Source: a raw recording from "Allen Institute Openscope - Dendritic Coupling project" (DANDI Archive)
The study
Awake, head-fixed mice, free to run on a wheel, watch Gabor-patch sequences and natural movies made familiar by habituation; later sessions violate the patterns. The project asks whether coupling between distal apical dendrites and cell bodies of pyramidal neurons depends on how well visual input matches predictions.

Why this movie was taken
It is one recording of many, not chosen for what it shows. Female mouse 698808 (Rbp4-Cre;Camk2a-tTA;Ai93, 118 days old), primary visual cortex, GCaMP6f in layer 5 pyramidal neurons (brighter when calcium rises with activity). Two-photon, two planes at once: left, nominal depth 11 µm, aimed at apical dendrites; right, 332 µm, aimed at cell bodies. Bright cells can ghost at the same spot in the other panel. Gabor sequences run throughout (four 0.3 s images, 0.3 s blank, every 1.5 s; 'fixed' block); pattern-violating sequences at 7.8-13.5 s and 34.9-37.6 s. Recorded running speed is 0 cm/s throughout. Clip 0-50.12 s, 160 frames, about 0.31 s apart, each averaging 3 raw frames (9.5 Hz), so single images within a sequence are barely resolved. Motion-corrected and denoised by the authors; fixed contrast per panel, gamma 0.7. Scale not recorded; the view may be rotated or mirrored.

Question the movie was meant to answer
How does activity in each plane vary over time, and does it relate to regular or pattern-violating sequences?

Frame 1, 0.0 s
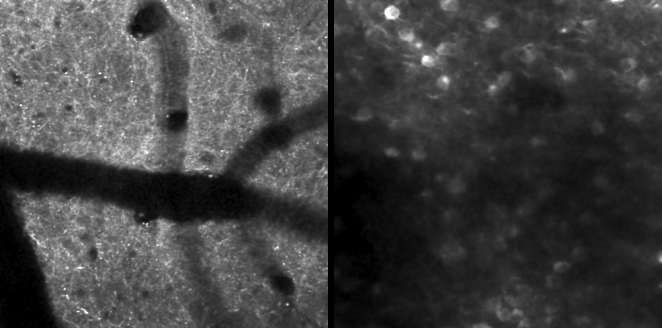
Layer 5 pyramidal neurons in primary visual cortex are being watched at two levels. Their cell bodies lie deep, and each sends an apical dendrite up to branch as a tuft beneath the pia. Basal and perisomatic inputs carry much of the feedforward visual drive, while the tuft receives mainly feedback from higher areas. In other work, tuft input that coincides with somatic spiking can trigger dendritic calcium spikes and bursts. The experiment asks whether this coupling shifts when a familiar Gabor sequence is violated.

At this moment the mouse is still and a regular sequence is running. Near the surface, GCaMP6f fills a dense mesh of fine processes dotted with bright puncta, probably tuft branches and spines, though axons may contribute. Blood vessels carry no indicator, so they stand out as dark trunks and branches. Deeper, scattered somata show cytoplasmic rings around dim nuclei, with short stretches of dendrite. A few much brighter cells cluster at one edge; they may be active, or simply express more indicator or hold high resting calcium. The dim half of this plane probably lies partly in the shadow of the overlying vessels. One frame cannot separate activity from expression, so this is the baseline.

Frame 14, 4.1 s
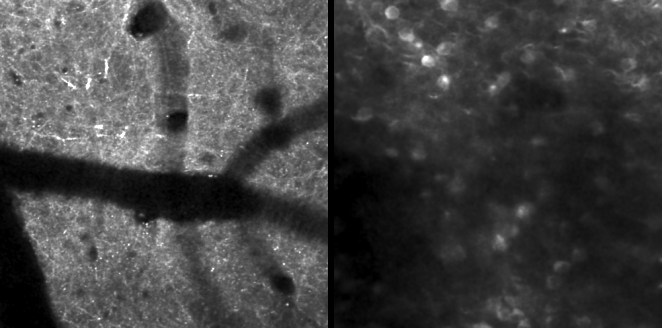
Between 3.5 and 4.1 s, calcium rises sharply in part of the apical tuft layer. Separate dendritic stretches between the vessels light up together from a quiet background, while most of the mesh stays unchanged. They are probably branches of one tuft, or a few, dipping in and out of the thin optical plane. Such broad, synchronous entry suggests a dendritic calcium spike or a back-propagating burst rather than input to single spines.

In the same interval at least two deep somata brighten. They lie beneath the large vessel, away from the active branches, so this is not ghosting. They could be the parent cells, but no connecting trunk is visible. The violations have not begun, so this activity arises during familiar sequences.

Of the bright cells noted at the start, the brightest dimmed within about a second, as did a few tuft segments, so these were falling from earlier activity. Its neighbours stayed bright, which fits higher expression or resting calcium.

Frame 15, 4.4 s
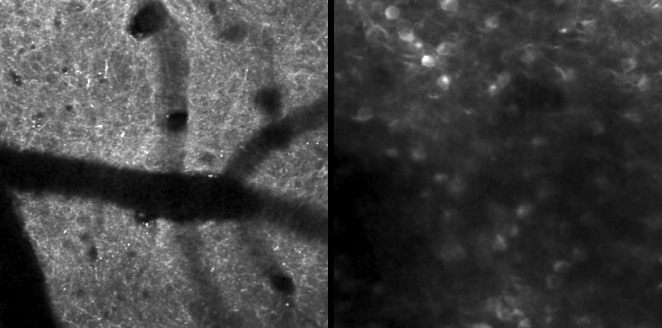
The dendritic calcium event is already ending. Within one 0.3 s step, most of the active tuft branches sink back into the mesh. The long stretch beside the large vessel vanishes almost completely, while a few short segments stay visible but thinner and dimmer. Neighbouring puncta and vessel edges hold steady, so calcium is falling rather than the branches slipping out of focus.

Such a quick fall suggests a brief spike or short burst, not a long plateau of tuft depolarisation. Thin dendrites have a lot of membrane for their volume, so pumps and exchangers probably clear calcium quickly, and GCaMP6f is fast enough to follow. The uneven decay could reflect different peak loads or branch thickness, or more than one parent cell.

The two deep somata beneath the vessel dim over the same step. This shared time course makes a somatic-dendritic link plausible, but simultaneous drive to unrelated cells would look the same. The bright cluster barely changes.

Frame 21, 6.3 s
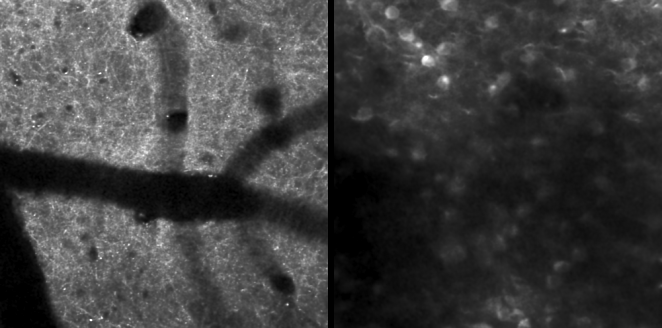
A second, separate set of apical tuft branches fires and recovers within this interval. Between 5.0 and 5.4 s, calcium jumps in branches on both sides of the descending vessel; these stay bright at 5.7 s, have largely faded by 6.0 s and are back in the mesh by 6.3 s. They are not the branches active at 4.1 s, so probably another neuron's tuft, or several, was recruited. Their synchrony again favours a dendritic spike or back-propagating burst over isolated synaptic input.

Deeper, a short dendrite-like process brightens and fades with them. It lies under a surface vessel, so it is not a ghost, but its link to the tuft is unproven.

The deep somata active earlier fade over more than a second, outlasting most of the first tuft event. Their smaller surface-to-volume ratio probably slows clearance, though further spiking is possible.

All this precedes the violations. Two events about one sequence apart cannot establish stimulus locking.

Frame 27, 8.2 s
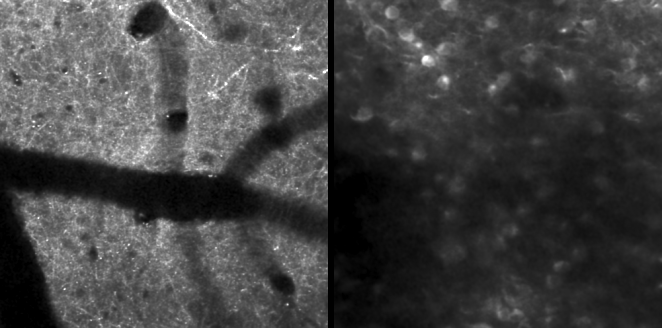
A third burst of tuft calcium has just begun. At 7.9 s these branches were indistinguishable from the mesh; by 8.2 s several separate stretches beside the descending vessel and out toward the edge of the field are bright together. This again suggests one regenerative or back-propagated event, probably in one tuft or a few. Their beaded look may reflect spines or swellings along thin dendrites.

The event starts within about 0.4 s of the first violating sequence. That timing is suggestive, but similar bursts occurred during familiar sequences, and the altered image may not yet have appeared.

The deep cells were active earlier. One soma at the edge brightened by 6.6 s and decayed over about a second. A short dendrite-like process elsewhere peaked near 7.6 s and had mostly faded when the tuft lit up, so neither rise coincides with the tuft event. No deep soma clearly rises with the tuft; its parent may lie outside this plane.

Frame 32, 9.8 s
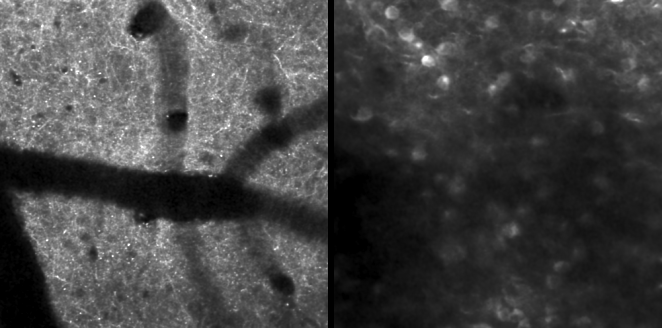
The third tuft event ends, small separate signals follow, and a set of branches seen earlier then fires again. Calcium in the branches beside the descending vessel stays high at 8.5 s, when segments on the vessel's other side strengthen, then largely clears by 8.8 s. A thin process below the large vessel also rises at 8.5 s and is nearly gone by 9.1 s, and a short stretch near it brightens at 9.5 s and fades. By 9.8 s the branches active at 5.4 s begin to light again, so the same tuft, or the same few, is being re-recruited.

The deep, dendrite-like process that accompanied those branches at 5.4 s rises with them again. This second coincidence strengthens the case that it belongs to the same neuron, though no trunk is visible. A soma cut by the field edge brightens by 9.5 s. Another, beneath the vessels, pulses at 8.5 s and rises again by 9.8 s, about one sequence later.

Violating sequences run throughout, yet these events are no larger or more widespread than earlier ones. No clear violation response has emerged.

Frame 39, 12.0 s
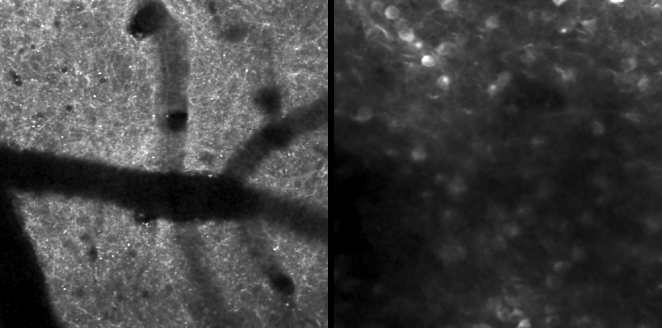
The tuft activity that began at 9.8 s grows into a broad dendritic event at 10.1 s, somewhat more extensive than those before it, with branches on both sides of the descending vessel and near the field's edge bright together. Most fade by 10.4 s and the rest by 10.7 s. The whole set active at 5.4 s takes part, joined by further branches, so a dendritic spike or back-propagating burst has probably recurred in that tuft while others fired too.

The deep process that rose with those branches at 5.4 s peaks with them at 10.1 s and falls with them, as fast as the tuft. That is what a trunk or proximal dendrite of the same cell would do. Two somata overlap the event: one beneath the vessels peaks at 10.1 s and is dim by 10.4 s, while another beneath the large vessel rises at 10.1 s, stays high at 10.4 s and decays more slowly.

Activity then spreads to other cells: a third soma by 10.4 s, a soma at the lower edge by 10.7-11.0 s, and a deep process by the bright cluster at 11.0-11.3 s. The short tuft stretch seen at 9.5 s lights again at 10.7 s. The tufts are largely quiet by 12.0 s although violating sequences continue, which argues against sustained violation-driven activation.

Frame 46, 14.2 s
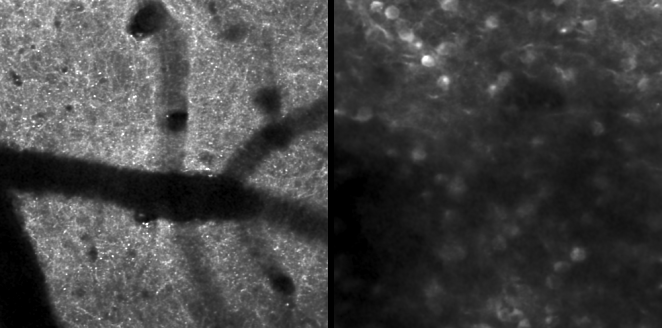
Activity shifts mainly to individual deep cells, while the apical tufts show only small, local signals. Short dendritic stretches near the smaller lower vessel and toward the field's edge brighten at 12.3-12.6 s, and others near the lower margin at 13.2-13.6 s. None joins into a broad, many-branched event like the earlier ones, so these could be local inputs, or small parts of tufts crossing the thin plane.

In the deep layer, the soma at the lower edge finishes decaying by 12.6 s. A cell in the bright cluster flares at 13.6 s, and a previously dim soma beneath the vessels rises sharply between 13.6 and 13.9 s and begins to dim by 14.2 s, which probably reflects brief bursts of spikes. No matching tuft event accompanies either: the spikes may not have invaded the tufts strongly, or the tufts lie outside the imaged plane. By 14.2 s another soma beside the cluster is high and the mesh near the surface has begun to brighten diffusely, by about 4% over 13.6 s, so many processes are gaining a little calcium at once.

These late rises follow the return of regular sequences at about 13.5 s, but one such transition cannot show that it caused them.

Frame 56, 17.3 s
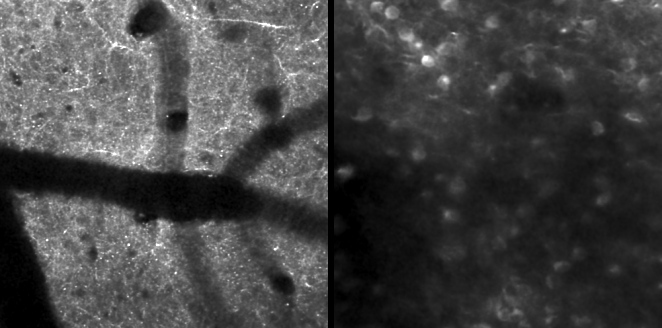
The apical tufts fire two broad calcium events about three seconds apart, against a raised background. The first begins at 14.2 s, peaks at 14.5 s and has mostly faded by 15.1 s. It lights branches chiefly below the large vessel and between its side branches, none of them part of the earlier sets, so a dendritic spike or back-propagating burst in a different tuft, or a few, is likely. A soma at the lower edge flares with it and decays more slowly: a candidate parent, but one coincidence is weak evidence.

The mesh as a whole stays several percent brighter from 14.2 s onward, and the deep layer brightens too, with more cells active than before. This looks like a general rise in excitability or arousal, though a slight shift in depth could contribute.

Deep cells take turns: somata flare at 15.8 and 16.1 s, and one at the edge is brightest at 17.0 s. By 17.3 s branches on both sides of the descending vessel light up together, including those shared by the events at 5.4 and 10.1 s. The deep process that accompanied both earlier events rises with them again. One end of it had flared at 16.4 s beside an active soma and faded by 17.0 s, so only the later rise belongs with the tuft.

Regular sequences are running, so a violation is not required.

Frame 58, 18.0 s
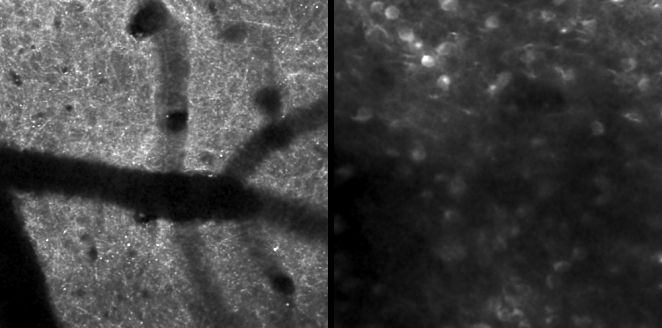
The broad tuft event peaks and then collapses. At 17.7 s calcium climbs further in branches that were already active, most strongly at a branching point beside the upper vessel, where its daughter branches light with it. Short stretches farther away brighten too, making this the most extensive tuft event so far, about twice the area of the one at 10.1 s. By 18.0 s nearly all have returned to the mesh, so a strong signal clears within about one sampling step. This again favours brief dendritic spikes or back-propagating bursts, probably in several tufts at once. The especially bright junction could reflect a thicker dendrite or local calcium entry.

Deep cells do not fall in unison. The edge soma and the one beneath the large vessel are already dimming at 17.7 s, while the tufts are still rising, so they fit poorly as parents. The deep process rises, peaks and falls in step with the branches it accompanied at 5.4 and 10.1 s. Three matches out of three, with the same fast decay, make it a likely trunk or proximal dendrite of the cell that owns those branches.

As the event ends, a compact spot lights near the smaller lower vessel, and a deep structure brightens at the field's edge. The raised background in both planes also drops back by about 18.3 s.

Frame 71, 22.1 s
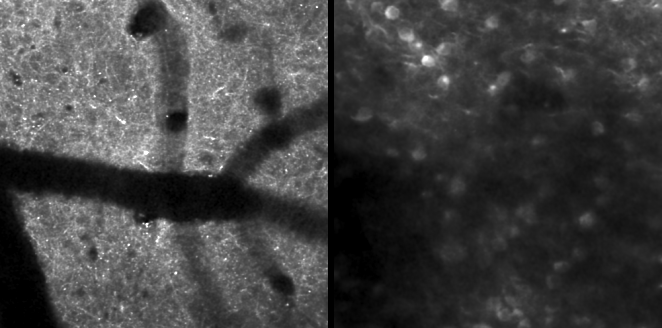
After the previous dendritic event, the apical tufts stay mostly quiet, then enter another broad calcium event. Between 21.4 and 22.1 s, separate branches brighten together on both sides of the descending vessel, along the large vessel and just below it. This spread again favours a dendritic spike or back-propagating burst in one or a few tufts over isolated inputs.

During the quiet stretch, deep cells take turns. One soma and a separate short process brighten by 19.2 s; the process has faded by 20.2 s. A different soma beneath the large vessel rises at 20.8 s and is falling by 21.4 s. With no broad tuft event visible alongside, these may be brief bursts that invaded their tufts weakly, or cells whose tufts lie outside the thin plane.

At 22.1 s a previously dim soma lights with the tufts, away from the active branches, so it is not a ghost. It is a candidate parent, but shared drive would look the same. Only regular sequences are running, which again shows that no violation is needed.

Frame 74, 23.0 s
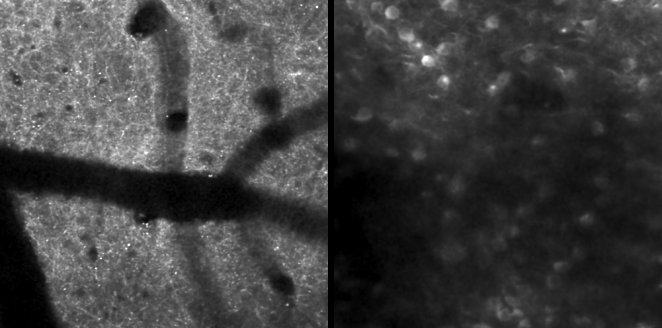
The broad apical tuft event ends while one deep cell peaks and recovers. Calcium in the branches beside the descending vessel and below the large one remains raised at 22.4 s, though already patchier, and has returned to the mesh by 22.7 s. As in earlier events, this fits a brief dendritic spike or back-propagating burst, not a sustained plateau.

A soma beneath the edge of the large vessel, already raised at 22.1 s, brightens further at 22.4 s, is falling by 22.7 s and is dim at 23.0 s. Its peak comes as the tuft signal declines, so it could be the parent, with its larger volume filling and clearing more slowly, or an unrelated cell that fired slightly later. A fainter deep soma nearby instead falls by 22.4 s, so more than one cell overlaps the event and timing alone cannot assign the tuft.

By 23.0 s both planes are quiet, although regular sequences continue.

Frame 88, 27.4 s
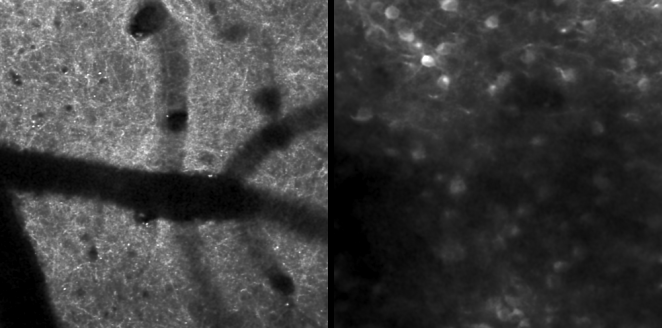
A compact set of apical tuft branches fires strongly on one side of the descending vessel, together with a deep soma. At 24.3 s several curved, beaded branches stand out there; they peak at 24.6 s and have largely faded by 24.9 s. A short stretch below the large vessel joins them. A dendritic spike or back-propagating burst in one tuft, or a few neighbouring ones, is likely.

The soma, beneath the large vessel and so not a ghost, also peaks at 24.6 s, then decays through 25.8 s, slower than the dendrites as before. It brightens again to about half that height at 26.8 s, and rose by similar or smaller amounts at 10.7 and 20.8 s, yet those tuft branches never responded. If it is the parent, only its strongest burst reached the tuft. In other work about 40% of somatic events in these cells fade before the tuft (PMC6974354). Otherwise the one coincidence was shared drive or chance.

Other cells act separately. A deep process and its adjoining soma flare at 23.3 s and again at 26.2-26.5 s. Three somata near the upper field edge are bright together at 25.5 s. At 26.5 s several somata along that edge flare while scattered short tuft stretches light on both sides of the large vessel, too dispersed to read as one event. All of this occurs during regular sequences.

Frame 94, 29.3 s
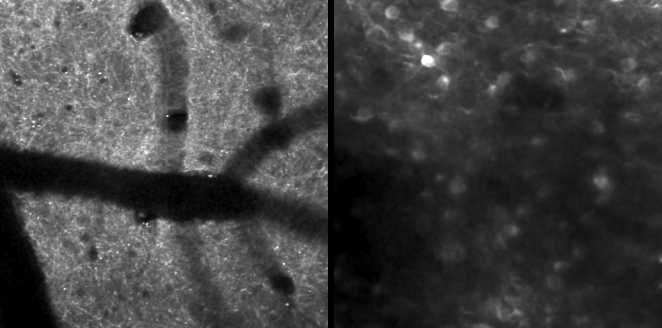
One layer 5 neuron in the bright cluster fires strongly while the apical tufts stay mostly quiet. Its soma jumps in calcium by 27.7 s and peaks at 28.1 s. Much of that rise is gone within about 0.6 s, leaving a smaller tail still present at 29.3 s. The cell body saturates the display, so its decline looks slower than it is. Processes radiating from the soma brighten with it, so calcium rises in the proximal dendrites too, probably driven by a burst of spikes. The cell's steady brightness before the burst, which barely varied, more likely reflects high expression or resting calcium.

The round spot that appears in the tuft layer at the same time lies at the soma's own position and copies its shape and time course, so it is almost certainly a ghost. Only a small, separate tuft structure near the field's edge lights at 27.7-28.1 s and is gone by 28.4 s, along with a short curved stretch below the large vessel. With no broad tuft event, the spikes may have invaded the tuft weakly, or the tuft may lie out of plane.

A deep structure at the field's edge brightens from 28.4 s, and another soma flares by 29.3 s, all during regular sequences.

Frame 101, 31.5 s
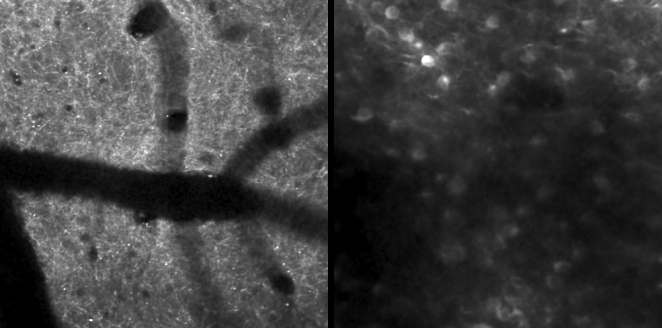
Deep layer 5 cells keep firing in separate, brief bouts while the apical tufts produce no broad event. The soma that flared at 29.3 s is still high at 29.6 s, drops sharply by 29.9 s and is near baseline by 30.3 s, so its spiking probably stopped after a short burst.

A second soma, below the large vessel, was already raised at 29.3 s. It peaks at 29.6 s, falls by 30.3 s, then rises again to a second peak at 31.2 s before dimming. These peaks lie about one 1.5 s sequence apart. The same cell pulsed earlier at about 2.5, 8.5, 10.1 and 24.9 s, and each time the gap was a whole number of sequences to within a sampling step. It therefore probably responds to a particular moment in the sequence, on some cycles and not others. Two of those pulses came during violating sequences, so the response does not need the regular pattern.

In the tuft layer, only small spots light at 30.9 s, one of them beside the descending vessel, and they are gone by 31.2 s, suggesting local dendritic calcium. A short process beside the bright-cluster soma brightens at the same time, but nothing links the two. That soma is by now close to its level before the burst.

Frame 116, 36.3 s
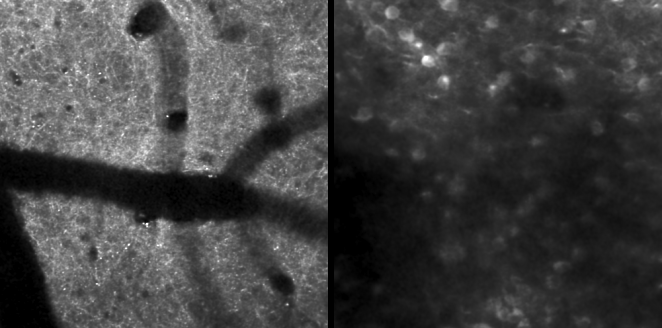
Deep layer 5 neurons keep firing singly, then a thin tuft branch lights up during the violating sequences. At 32.5-32.8 s two somata in the dim half flare, together with an elongated process nearer the cluster and a second cell in the bright cluster; the process is nearly gone by 33.1 s. A soma off the end of the large vessel's side branch, at most slightly raised at 33.1 s, shows a bright calcium ring at 34.0 s. It dims through 34.7 and 35.3 s and is near baseline by 36.3 s, as expected after a brief burst. The second cluster cell fires again, more strongly, with a short process nearby at 34.0 s, and most of both signals is gone by 34.7 s. All these rises precede the violations at about 34.9 s, so familiar sequences or internal drive must explain them. The cell that fired at 27.7 s is back near its earlier level.

At 36.3 s, beaded dendrite segments and a compact spot brighten below the large vessel, having been quiet at 35.3 s. Calcium may be entering one branch and its spines, or a wider event may be beginning. A faint deep process rises too, with no visible link. The onset falls within the violating block, but similar tuft activity occurred without violations.

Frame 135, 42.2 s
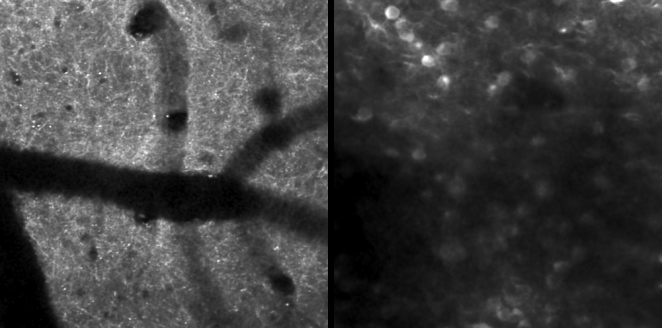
One layer 5 neuron at the outer end of the bright cluster fires two strong bursts soon after regular sequences return at about 37.6 s. Its soma is little changed at 38.1 s, peaks at 39.1 s, falls most of the way back by 40.0 s, then peaks again at 40.3-40.7 s and declines to be much dimmer at 42.2 s. The peaks lie about 1.5 s apart, one sequence, so the cell may answer the same image twice rather than hold one long response. Its delayed start cannot be tied to the pattern switch.

The beaded tuft branch below the large vessel remains partly raised at 37.2 s, then fades by 38.1 s without visibly becoming a wider event. At 39.4 s a few tuft stretches above and below that vessel brighten, including long, faint, beaded ones. At 40.3-40.7 s another scattered set lights on both sides of it and has largely faded by 41.3 s, probably parts of one or more tufts crossing the plane. They overlap the soma's two bursts, but no link is traceable; the tuft-layer spot near the soma's own position is probably a ghost.

Other cells fire singly: a process with a hazy soma at 38.5 s, one soma at 39.4 s and another at 40.0 s. By 42.2 s, a soma cut by the field edge and a process near the cluster have brightened.

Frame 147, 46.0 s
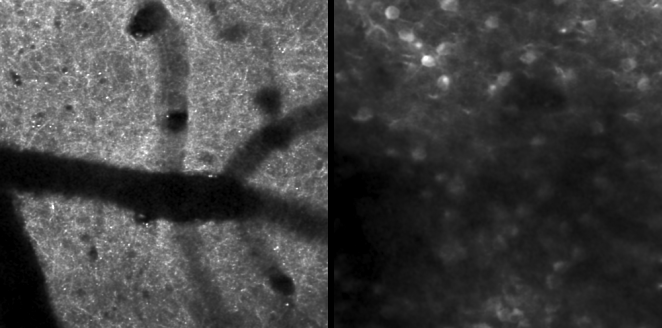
Deep layer 5 cells fire in turn while the apical tufts stay almost silent. The edge soma and cluster process active at 42.2 s have dimmed by 42.9 s, when a short process and the hazy soma beside it flare together. Both are near baseline by 43.5 s, so calcium probably entered the soma and proximal dendrite of one cell during a brief burst. The soma at the outer end of the bright cluster then fires again, brightening at 43.5 s and declining through 46.0 s, as a cell near the lower margin rises and fades by 44.1 s. One soma flares at 44.8 s, and its neighbour rises more weakly at 45.4 s as the first falls.

This staggering suggests cells driven at different moments, perhaps by different images, but one pass cannot show tuning. No broad tuft event accompanies them; only a short stretch below the large vessel lights from 45.4 s, probably local dendritic calcium. Only regular sequences are running.

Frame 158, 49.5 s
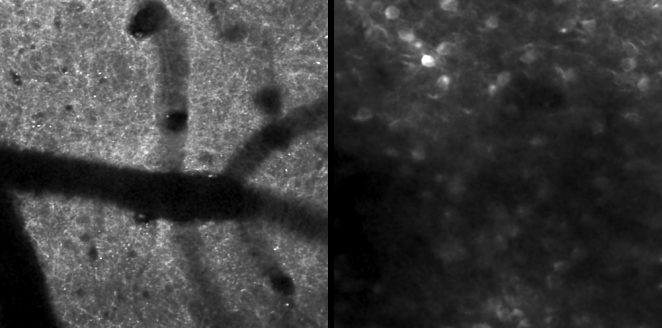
A layer 5 neuron in the bright cluster fires strongly, the same soma position as the burst at 27.7 s, and a moderate tuft event follows. The soma changes little through 47.9 s, jumps in calcium by 48.2 s, then falls through 48.9 s and is only slightly raised at 49.5 s. Fine processes beside it brighten at the peak, so a burst of spikes probably loads its proximal dendrites too. The round tuft-layer spot at 48.2 s sits at the soma's own position and is almost certainly its ghost.

Before it, a diffuse rise passes through both planes at 46.3 s, and a short deep process near the cell flares at 47.3 s and is much dimmer by 47.9 s, apparently a separate dendritic event.

At 48.9 s, small tuft spots light beside the descending vessel and just below the large one. By 49.2 s several short branches far from that vessel, near the field's edge, and a thin stretch beside the smaller lower vessel are bright together. Nearly all fade by 49.5 s. This is smaller than the widest events but at least as extensive as the one at 5.4 s, and again suggests a dendritic spike or back-propagating burst. It peaks about a second after the soma, with no trunk linking them, so the bright cell is an unlikely parent. With regular sequences running, strong firing again needs no violation.

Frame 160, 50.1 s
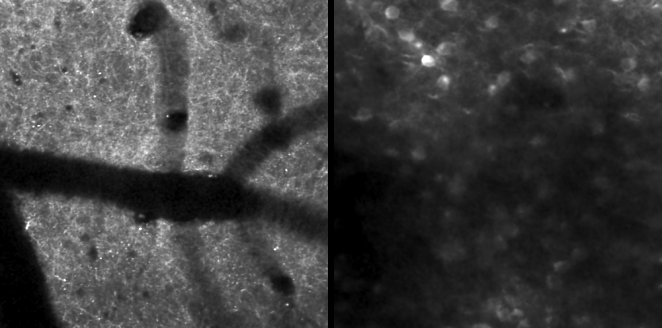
A few apical tuft segments take in calcium as the recording ends, with no matching rise among the deep layer 5 cells. By 50.1 s a short, thick stretch of dendrite at the edge of the large vessel's downward-running neighbour, and a beaded stretch farther along that vessel, stand out from the mesh. The beaded stretch shows at most a hint of a rise at 49.8 s, when a single spot just below the large vessel has already brightened. This same stretch lit at 9.5 and 10.7 s, so it is a dendrite that can be recruited repeatedly; the thick stretch had shown no comparable rise. Their near-simultaneous onset suggests parts of one tuft crossing the thin plane, possibly the start of a dendritic spike, but local synaptic input would look the same and the clip stops before the event could spread or decay.

Deep somata barely change, and the bright-cluster cell is only slightly raised after its burst at 48.2 s, so a parent is either out of plane or silent.

Across the clip, similar tuft and somatic events occur during regular and violating sequences, with no consistent violation response visible. Activity does keep time with the sequence itself: average calcium in both planes rises and falls weakly every 1.5 s.

